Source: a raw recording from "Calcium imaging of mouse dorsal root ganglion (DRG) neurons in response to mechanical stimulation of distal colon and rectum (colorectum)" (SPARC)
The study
The authors image whole DRGs, ex vivo and still connected to the colorectum, to characterise how colorectal sensory neurons respond to mechanical and chemical stimuli and where they lie in thoracolumbar and lumbosacral ganglia.

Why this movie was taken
It is one recording of many, made to survey ganglia from T12 to S1; nobody chose it for what it shows. It films the L6 DRG of a male mouse, 14.5 weeks, saline group. VGLUT2 sensory neurons express GCaMP6f (brighter when calcium rises); widefield. Only a small share of the neurons serve the colon. The stimulus, read from the file name, is probably graded colorectal distension (15 to 60 mmHg); onset times are not recorded. "lyr3" may mean a focal layer, which is unsure. Top: fluorescence as deposited, reduced in size. Bottom: the same field aligned, each spot's rise over its baseline relative to its surroundings (black none, white 4%), lightly smoothed. It hides whole-field changes; movement, focus shifts or debris can light it up, and rings or crescents are probably dust. 172 frames, 0 to 39.9 s, one kept in 14 of 2400, so brief events can be missed. Scale not recorded; the record's pixel size and frame rate don't fit this file.

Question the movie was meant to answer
Does fluorescence change in any individual neurons during the recording, and if so, where and when?

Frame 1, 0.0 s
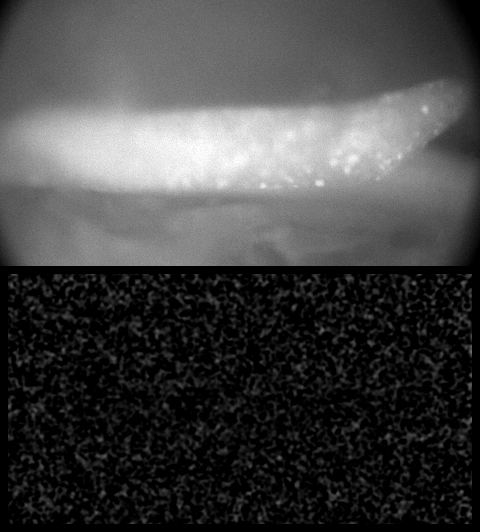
The L6 ganglion holds the cell bodies of sensory neurons whose single axon splits in two, one branch running to peripheral tissue and the other to the spinal cord. In a colonic afferent, stretch of the gut wall opens mechanically gated channels in the peripheral ending, and spikes travel up the axon. Where they invade the soma, voltage-gated calcium channels open, and GCaMP6f in these VGLUT2 neurons brightens within a fraction of a second, then fades as calcium is pumped out or buffered. The experiment, probably graded colorectal distension, asks which somata do this; few should, since most L6 neurons serve other targets such as skin, muscle and other viscera.

At the start the ganglion appears quiet. Individual somata stand out along one margin and toward the tapered end, while the thick middle glows diffusely, probably because widefield light mixes many neurons and axons above and below focus. Those bright cells are not necessarily firing: high GCaMP expression, raised resting calcium or injury during dissection could each explain them. The map of rises over baseline shows only fine-grained noise, as strong outside the ganglion as within it, with no soma-sized rise, so no neuron can yet be called active.

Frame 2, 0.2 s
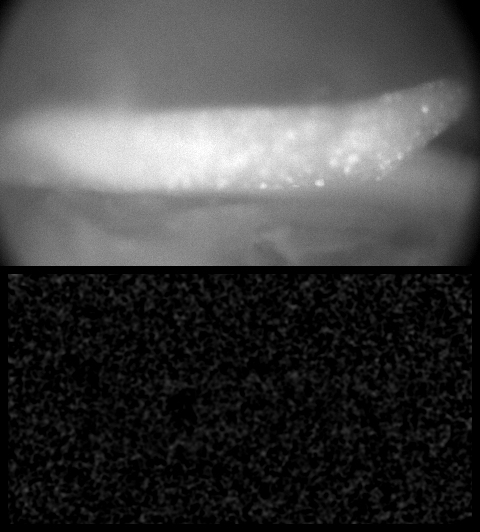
The sensory neurons stay at rest over this fifth of a second: no soma brightens, and the same cells stand out along the ganglion's margin and tapered end as before. The map of rises still carries only fine grain, fainter than at the start and no stronger inside the ganglion than outside it, so the drop reflects noise, not neurons falling silent.

GCaMP6f can report a burst of spikes within such an interval, so no cell whose soma is in focus seems to have begun a strong discharge. Single spikes could still be missed, since each adds little calcium and out-of-focus glow dilutes a small rise. The quiet fits an unstimulated ganglion, where most sensory neurons fire rarely without input from their endings, but with the stimulus onset unknown it cannot show whether the gut has yet been distended. That the bright somata hold steady fits high expression or raised resting calcium, though so short a stretch cannot separate them.

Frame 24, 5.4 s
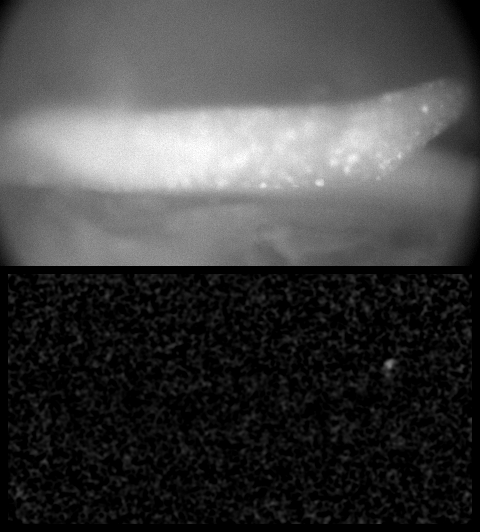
One sensory neuron has probably begun to fire. From 3.3 to 3.7 s calcium climbs in a soma just inside the ganglion's edge near the tapered end, on the margin opposite the row of bright cells, and it stays raised through 5.4 s. If this is spike-driven calcium entry, a rise lasting almost 2 s fits repeated firing better than one spike, whose GCaMP6f signal usually fades within about a second, though slow clearance could also prolong it. The local rise is only about 3%, probably because out-of-focus glow dilutes it.

The ganglion itself shifts between 3.0 and 3.3 s, by only about 3% of a soma's width, and stays displaced as the neuron fires. A pull through the nerve from a gut being distended would explain both, and published work on this preparation used stepped distension, 5 s per step [PMC6513768]; without a pressure record this is a guess. So small a shift should not by itself produce the rise, and the bright somata show none. One responder at this point would fit a low-threshold colonic afferent.

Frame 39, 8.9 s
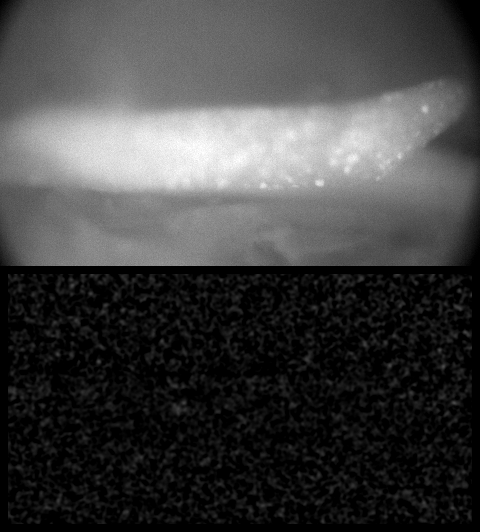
At least two more neurons have probably joined the first, and by 8.9 s the two near the tapered end have largely fallen quiet. The first soma keeps its raised calcium until about 8.2 s, almost 5 s in all, which strengthens the case for repeated firing. A second, smaller soma near the tip is faint at 5.8 s, clear by 6.1 s and peaks around 7.5 s. A third, broader and dimmer, appears between 5.6 and 6.5 s in the thick middle, probably from a deeper, out-of-focus neuron, and is still faintly there at 8.9 s.

Staggered onsets argue against a single tissue shift, since the ganglion has already been displaced for over 2 s when the later two rise; afferents that need longer or stronger stretch could explain the delay. The two near the tip dim together from 8.2 s, as the ganglion moves back towards its starting place, and fade about as fast as GCaMP6f usually decays once spikes stop. A load on the gut being released would explain the shared offset and the movement together. The steadily bright marginal somata still show no rise.

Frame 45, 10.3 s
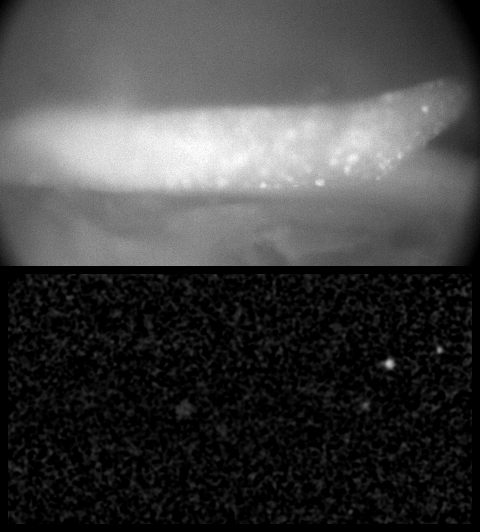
The same three sensory neurons have probably fired again, almost together, and a fourth has joined. After the middle neuron fades out by about 9.6 s, calcium begins to rise in the first soma and, faintly, in the middle one at 9.8 s. The small cell near the tip is clear by 10.0 s. By 10.3 s the first is much the strongest and still climbing, and a new soma is brightening deeper in the tissue, beside the cluster of steadily bright cells.

The ganglion jolts at 9.6 s, by about 8% of a soma's width, just before these onsets, then settles within half a second while calcium goes on rising, so movement does not simply mimic the signals. DRG somata have almost no synapses with one another, so recruitment within half a second favours a shared peripheral drive. A second distension step is the likeliest, about 6.3 s after the first shift of the tissue, and the fourth neuron's arrival would then suggest a higher threshold. Glial coupling is known to synchronise some DRG neurons, but these cells lie far apart.

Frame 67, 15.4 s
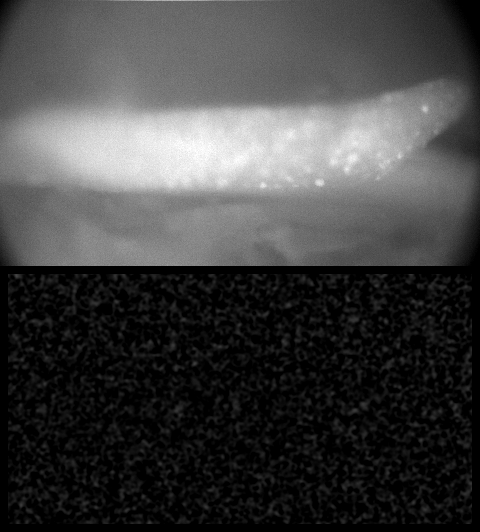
The responding neurons hold a sustained discharge for nearly 5 s, each with its own time course, then fall silent nearly together. The first soma peaks around 10.5 s and declines slowly, as expected if its firing adapts. The small cell near the tip fades by about 12.4 s, perhaps a faster-adapting afferent. The fourth neuron climbs until about 11.7 s, dips, and climbs again to match the first by 14.0 to 14.5 s; its compact signal suggests that it lies near focus. The middle neuron waxes and wanes. A faint rise beside the fourth, within the bright cluster, at 14.0 to 14.5 s is too weak to call.

From 14.7 s the three remaining signals fall together, and by 15.4 s they have almost sunk into the grain, a speed at which pumps and buffers could clear calcium once spikes stop. The ganglion slips back slightly between 14.2 and 14.7 s, just before this fall, while its bright cells stay equally sharp. A second shared offset with a movement of the tissue strengthens the case that a distending load, lasting about 5 s, has been released.

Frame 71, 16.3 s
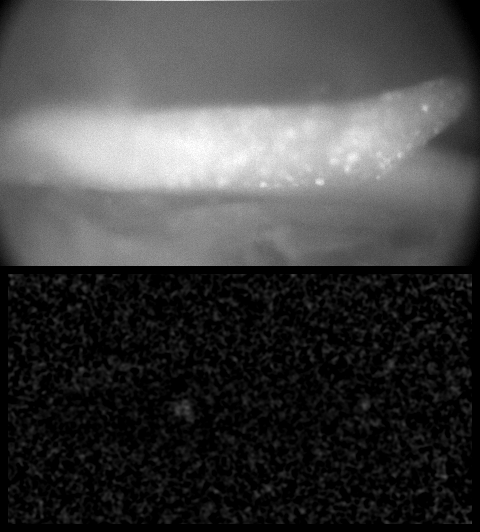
The ganglion stays quiet for most of this second, then at least two of the earlier responders probably begin to fire again. No soma-sized rise stands out from 15.6 to 15.9 s; at 16.3 s calcium rises in the broad middle neuron and in the compact fourth neuron beside the bright cluster. The first soma's site also rises weakly, and the small cell near the tip shows nothing clear.

The whole ganglion shifts again at 16.1 s, by about a tenth of a soma's width, which also lights a streak outside it. This is the third such displacement, at intervals of about 6.4 s and larger than the others, and each time neurons fire just afterwards. That regular spacing fits a timed series of growing gut distensions better than spontaneous contractions, though the pressure itself is not shown. Movement could still create a false rise in a single frame, so persistence at the same sites is needed to confirm firing.

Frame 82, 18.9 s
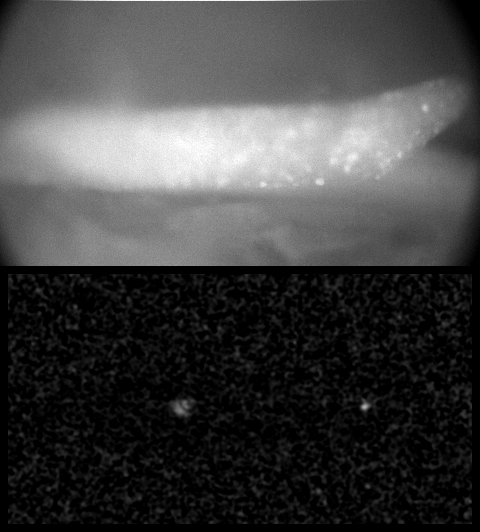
The middle neuron and the compact fourth neuron are now firing in a sustained way, with little from the two tip neurons that led the earlier bouts. Calcium in both climbs steeply between 16.3 and 17.0 s, then stays on a rough plateau through 18.9 s, as expected if continued spiking brings calcium in about as fast as pumps remove it. The ganglion remains displaced throughout, and other parts of the tissue moved with it without brightening, so movement is an unlikely explanation.

The first soma's return is weak and brief: its calcium is raised at 16.3 and 16.6 s and fades after that. If the load is now larger, this neuron is responding less to more stretch, which suggests adaptation or fatigue after its long discharges, or that its ending lies in a stretch of gut loaded less this time. The small tip cell is at most faint. Another neuron, close beside the fourth and within the bright cluster, probably fires a short burst at 18.0 to 18.2 s.

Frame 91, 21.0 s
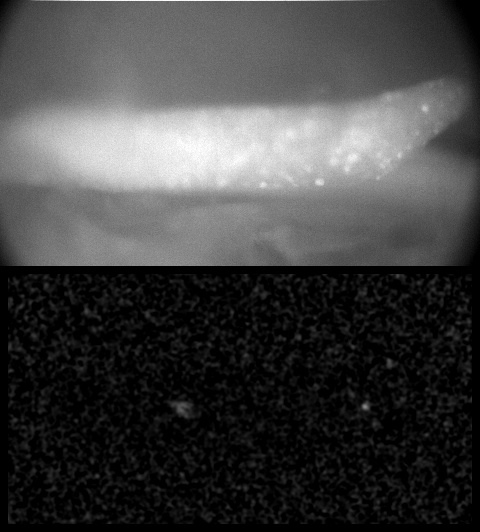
The middle neuron and the compact fourth neuron keep firing for more than 4 s, so spikes probably continue to replace the calcium their pumps remove. The middle one declines gently, as an adapting afferent would. The fourth holds its level to 20.5 s and is clearly weaker at 21.0 s, when the ganglion starts to move back; slower firing as the load is released would explain this.

The first soma fires weakly in bursts: calcium at its site, just inside the margin opposite the bright row, is raised from about 19.4 to 20.1 s and again at 21.0 s. Each burst is less than half as strong as its earlier discharges, as from an afferent near threshold or partly adapted.

The neuron beside the fourth, within the bright cluster, probably fires again from 20.3 to 21.0 s. It lies at the same spot as the brief rise at 18.2 s, and the ganglion was still during both, so a genuine fifth responder has become more likely than movement of the bright cells, though it stays weak.

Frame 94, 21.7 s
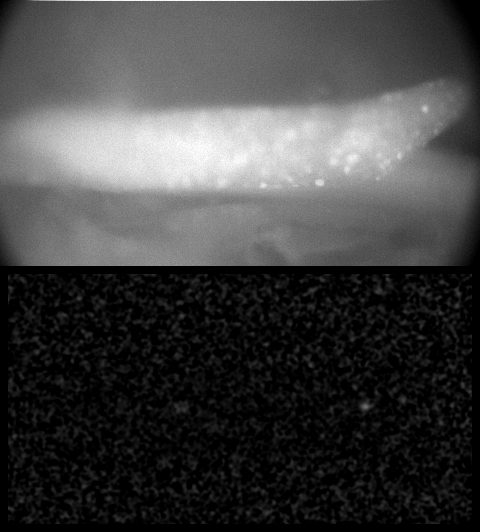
The middle neuron is probably falling silent while the compact fourth neuron keeps firing. The middle soma's signal shrinks step by step from 21.2 s and is about half its former level at 21.7 s. This gradual loss fits pumps and buffers clearing calcium after spiking slows or stops. The fourth soma's signal dims only a little, so some spikes probably still reach it.

The ganglion moves back between 21.0 and 21.2 s and then stays still, without losing sharpness. The middle signal fades for half a second after that movement is over, which is how calcium behaves, not a displaced speck. If the movement marks release of a distending load, about 5 s after it was applied, the two neurons differ in how they respond: the middle one stops with the load, while the fourth probably continues in an after-discharge or clears its calcium more slowly.

The first soma's weak return fades by 21.5 s, as a short burst would, and the probable fifth neuron is lost by 21.2 s.

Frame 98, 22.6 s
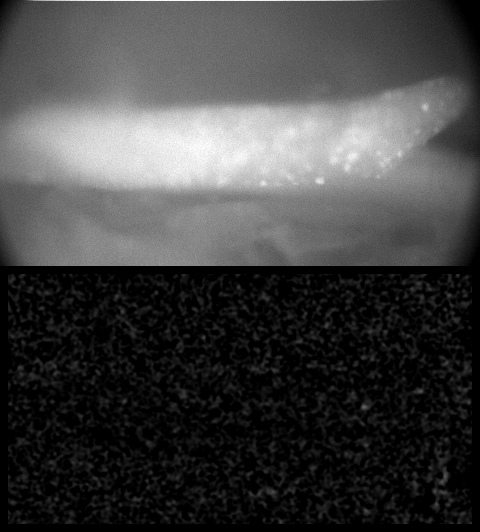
The bout is ending: the middle neuron falls silent and the compact fourth neuron is probably slowing. The middle soma's last trace merges with the grain by about 22.4 s. The fourth's calcium falls from 21.7 to 22.4 s, then stays weak but visible to 22.6 s. That is slower than its drop before 15.4 s, so a few spikes probably still replace some of the calcium being cleared.

As these fade, another neuron in the tapered end, between the bright tip cell and the margin with the bright row, fires what is probably a short burst. Its calcium emerges at 21.9 s, peaks at 22.2 s and is falling by 22.6 s. It lies about five soma widths from the small tip cell, so it is a different neuron. Its burst begins and peaks while the ganglion is still, between two displacements, so movement does not explain it, and a separate input or spontaneous firing is likelier than the drive shared by the others. At 22.6 s the ganglion jumps again, by about a fifth of a soma's width.

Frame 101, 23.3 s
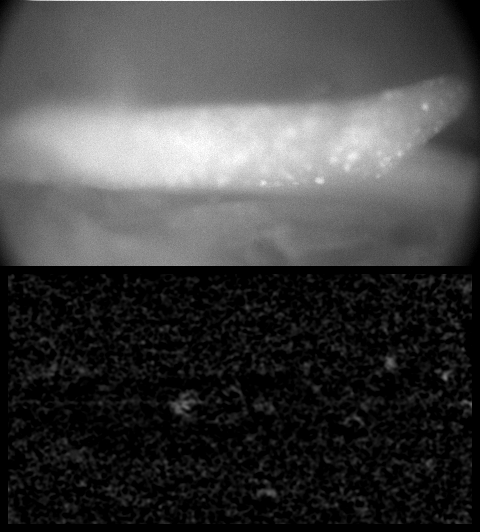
The first neuron, just inside the margin near the tapered end, has probably begun a new bout. Calcium at its site is faintly raised at 22.9 s, clear at 23.1 s and holds at 23.3 s, so spikes are probably invading that soma again. The fourth neuron's remnant weakens further but probably does not vanish, so some firing or uncleared calcium remains there.

The bout follows the jump of the ganglion at 22.6 s, which grows to about a quarter of a soma's width and holds. This is the fourth and largest displacement, again about 6.5 s after the one before, as expected from the strongest of a series of distension steps.

A broad rise grows at the middle neuron's site over the same frames. Its ring-like texture is probably dust made visible by the displaced tissue, as are a crescent at the bright cluster and a patch outside the ganglion, but renewed firing beneath it is likely. A new spot at the tip appears at 23.3 s; it lies about three soma widths from the small tip cell, so it is probably a different neuron beginning to fire.

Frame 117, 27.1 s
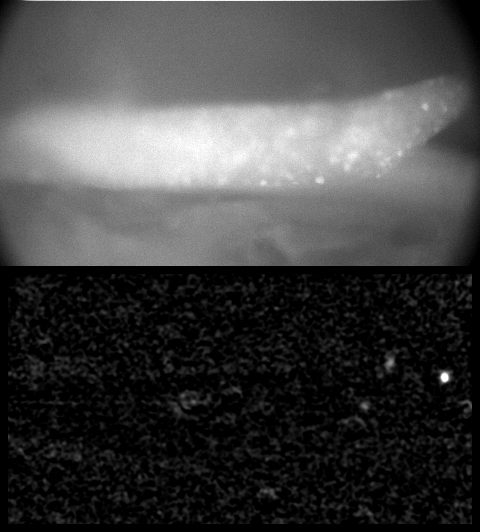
A neuron at the tip of the ganglion has begun the strongest response so far, probably a high-frequency discharge. The weak spot seen at 23.3 s was its onset: calcium climbs steeply to about 11% over baseline by 24.0 s, peaks near 13% at 25.2 s and eases to about 10% by 27.1 s, which the map's 4% ceiling hides. That decline under a steady displacement fits adaptation of its firing. The soma now stands out in the raw fluorescence beside the steadily bright tip cell, which shows no rise; this argues against movement. It probably lies near focus, so its size need not mean it fires faster than deeper responders. If the displacement marks the strongest distension, silence until now would suggest a high-threshold afferent.

The first neuron weakens near 23.8 s, then strengthens to about 25.5 s and keeps firing. The fourth, lowest at 24.5 s, strengthens to about 26.6 s. The middle site keeps its ring-like texture from dust, but averaged over the whole soma its calcium stays about 1% up, as in earlier bouts, so the neuron is probably firing too.

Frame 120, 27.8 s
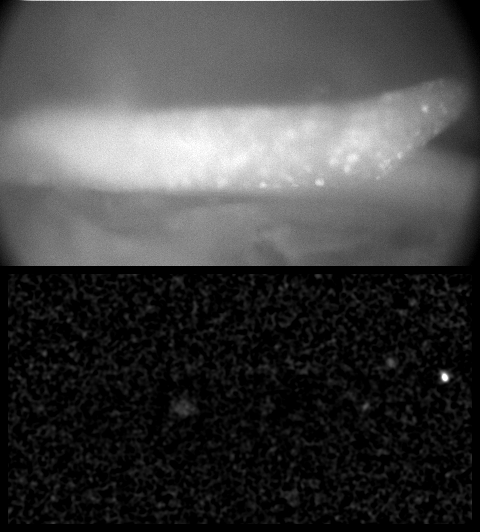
The tip neuron's calcium is falling while the first and fourth neurons probably slow. The map still shows the tip near its ceiling, but its rise over baseline drops from about 10% at 27.1 s to 7% at 27.8 s, so its firing has probably slowed or stopped. The first and fourth somata hold until 27.3 s and then lose about 40% of their signals by 27.8 s, as expected when pumps clear calcium faster than fewer spikes admit it.

The ganglion returns to its former place between 27.3 and 27.8 s, about 5 s after it was displaced. Three neurons dimming as it does so suits release of a common load, as at the end of the earlier bouts.

The middle neuron is also probably active: its ring gives way by 27.8 s to a smooth, broad patch. Crescents elsewhere vanish as the tissue returns, so the ring was probably dust displaced against the tissue, overlying a genuine but blurred calcium rise.

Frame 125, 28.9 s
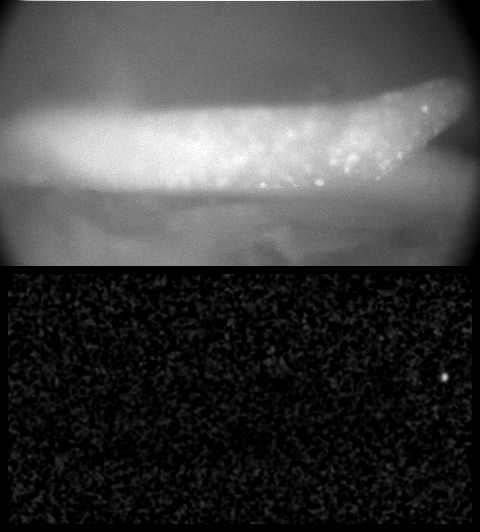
The tip neuron's calcium is now recovering, while the other three responders fall silent almost together. The first soma sinks into the grain by about 28.2 to 28.5 s, and the fourth and the broad middle signal follow by 28.9 s. The ganglion has stopped moving by 27.8 s and its cells stay sharp, so these fading signals are calcium being cleared, not tissue sliding back. This near-shared offset in widely separated cells again suits a common drive ending, such as gut pressure falling.

The tip soma falls from about 7% over baseline at 27.8 s to about 4% at 28.9 s, yet remains clearly raised. Its spikes have probably slowed or stopped. The lag may only reflect a larger calcium load, which takes pumps and mitochondria longer to clear, though some residual firing is possible. This partial recovery weakens the idea of irreversible calcium overload in a damaged cell; a full return to baseline would weaken it further.

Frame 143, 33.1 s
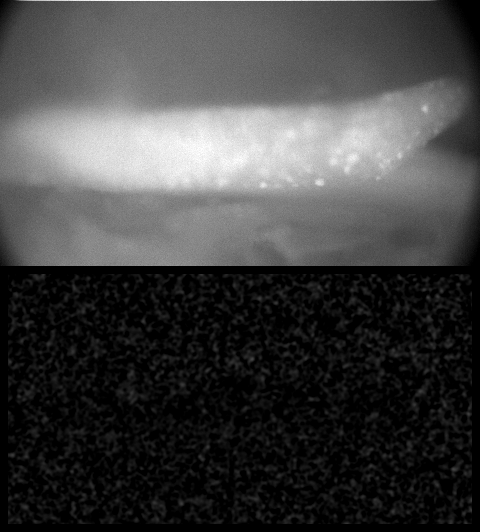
The tip neuron completes its recovery, so its spikes have probably stopped and pumps have brought calcium back to rest. Its rise is about 2.5% by 29.6 s and 1 to 2% around 30.3 to 31.3 s, and it is lost in the grain by 31.7 s; the soma no longer stands out beside the steadily bright tip cell. The decay has a time constant near 1.6 s. This return to baseline makes irreversible calcium overload in a damaged cell unlikely, and the nearly smooth decay suggests clearance of a large load with little residual firing.

At 31.7 s the neuron between the bright tip cell and the margin with the bright row fires another burst, at the site that responded near 22.2 s. Its calcium peaks at 32.0 s and fades by about 33.4 s. The ganglion is motionless, so this is a neuron firing on its own schedule, outside the displacements that pace the others. A faint, broad rise in the thick part, visible from about 31.5 s, lies some five soma widths from the middle neuron, so it is not that cell; it stays tentative. The first and fourth somata remain quiet.

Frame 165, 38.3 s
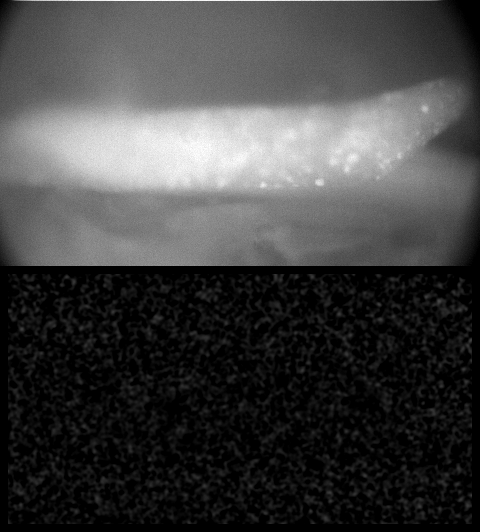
A weak, short rise in the tapered end is the last event before the ganglion falls silent, and it probably comes from a neuron not seen before. Calcium emerges at 33.6 to 33.8 s, peaks at 34.1 s, is weaker and more diffuse at 34.8 s and is lost by about 35.2 s. The spot lies between the first and fourth neurons, more than two soma widths from the first, whose own site stays at rest. Its blurred outline suggests a soma below focus, and about 1% over baseline for just over a second fits a few spikes. The ganglion is motionless, so movement does not explain it, but one event at a new site stays tentative. The broad signal in the thick part is strongest near 33.4 s and fades by about 35.9 s, also unassigned.

From 35.9 to 38.3 s no soma-sized rise stands out, and the first, tip and fourth neurons remain at rest. The marginal somata are still in focus, so lost focus is unlikely to explain the silence. A peripheral drive that has ended would fit, as the ganglion's position has not changed since 27.8 s.

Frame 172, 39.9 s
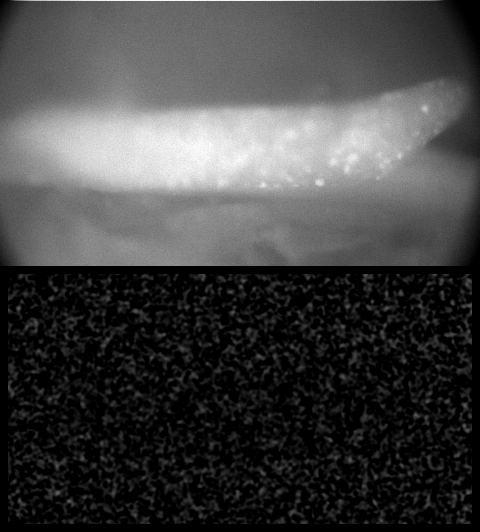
The ganglion ends the recording at rest: no soma-sized rise appears from 38.3 to 39.9 s, and the sites of the first, middle, fourth and tip neurons stay at the grain. The coarser grain in the last frame is as strong outside the ganglion as inside it, as at the start, so it reflects noise rather than renewed firing. With the silence since about 36 s, this makes about 4 s without a detectable burst, although sparse single spikes could be missed.

The neurons' calcium has therefore returned to its resting level, as expected when spiking stops and pumps keep up, and the bright marginal somata never joined in. The ganglion has also lain still for 12 s, since the last of its four displacements. A few responders among many quiet cells, active mainly during those displacements and silent without them, would suit sparse visceral afferents driven by four steps of colorectal distension. The pressure was not recorded, so this stays an inference, and traction on the nerve itself could contribute.

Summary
Sensory neurons in the ganglion carry spikes from peripheral endings. When spikes invade a soma, calcium enters and GCaMP6f brightens; pumps and buffers then restore rest. Here most somata stayed quiet, while a few fired in bouts timed to four small displacements of the ganglion, each held about 5 s (3.3 to 8.4, 9.6 to 14.6, 16.1 to 21.0 and 22.6 to 27.6 s). The last two were the largest. They probably mark the steps of gut distension.

In the first, the first neuron, near the tapered end, rose by 3.7 s; a small tip cell and a blurred middle neuron followed by about 6 s. In the second these three returned and a fourth, beside the bright cluster, joined. In the third the middle and fourth dominated, with weak bursts in the first and probably in a fifth beside the fourth. In the fourth a separate tip neuron gave the strongest response, about 13% at 25.2 s, while the first, fourth and middle were active. These three fell silent by 28.9 s; the tip neuron recovered by 31.7 s. One more neuron, between the bright tip cell and the margin, burst near 22.2 and 32.0 s, outside the displacements.

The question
Yes. Calcium changed in at least five or six individual neurons. The tip neuron is surest: 27.1 s shows it in both views, and its signal is gone at 39.9 s. The first and fourth are convincing because they recur at fixed sites (10.3 and 27.1 s). The small tip cell (7.5 and 10.5 s) and the twice-bursting cell (22.2 and 32.0 s) lie at sites of their own. The middle neuron is probable: blurred and overlain by likely dust, but its signal outlasts the movement. The fifth is weaker. A rise at 34.1 s lies between the first and fourth, not at the first, and is unconfirmed, as is a broad patch near 33 s. Movement alone does not explain the main responders, since most of the ganglion moved equally without brightening.

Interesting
1. The displacements began about 6.4 s apart and the main bouts began and ended with them. Published work on this preparation used 15, 30, 45 and 60 mmHg steps of 5 s [PMC6513768]. Another distension recording of this ganglion shows the same rhythm, with the first, middle, fourth and tip neurons responding again; two shear-flow recordings do not show it. Confident in the timing, fairly confident in distension; the pressures are inferred, and pulling on the nerve could contribute. Record pressure, then repeat with the nerve cut.

2. The neurons may have different thresholds. The first answered the first step, the fourth not until the second, the tip neuron only the largest. The first weakened in the third step, so adaptation also matters. In the companion recording the tip neuron fired in the second step too, so its threshold is not fixed. Moderate confidence. Repeat steps in random order with longer rests.

3. The brightest marginal somata never visibly responded. High expression, raised resting calcium, injury or other targets could explain this. Fairly sure of their silence, though saturated indicator could hide small rises. Test with potassium depolarisation, a viability dye and a ratiometric calcium indicator.

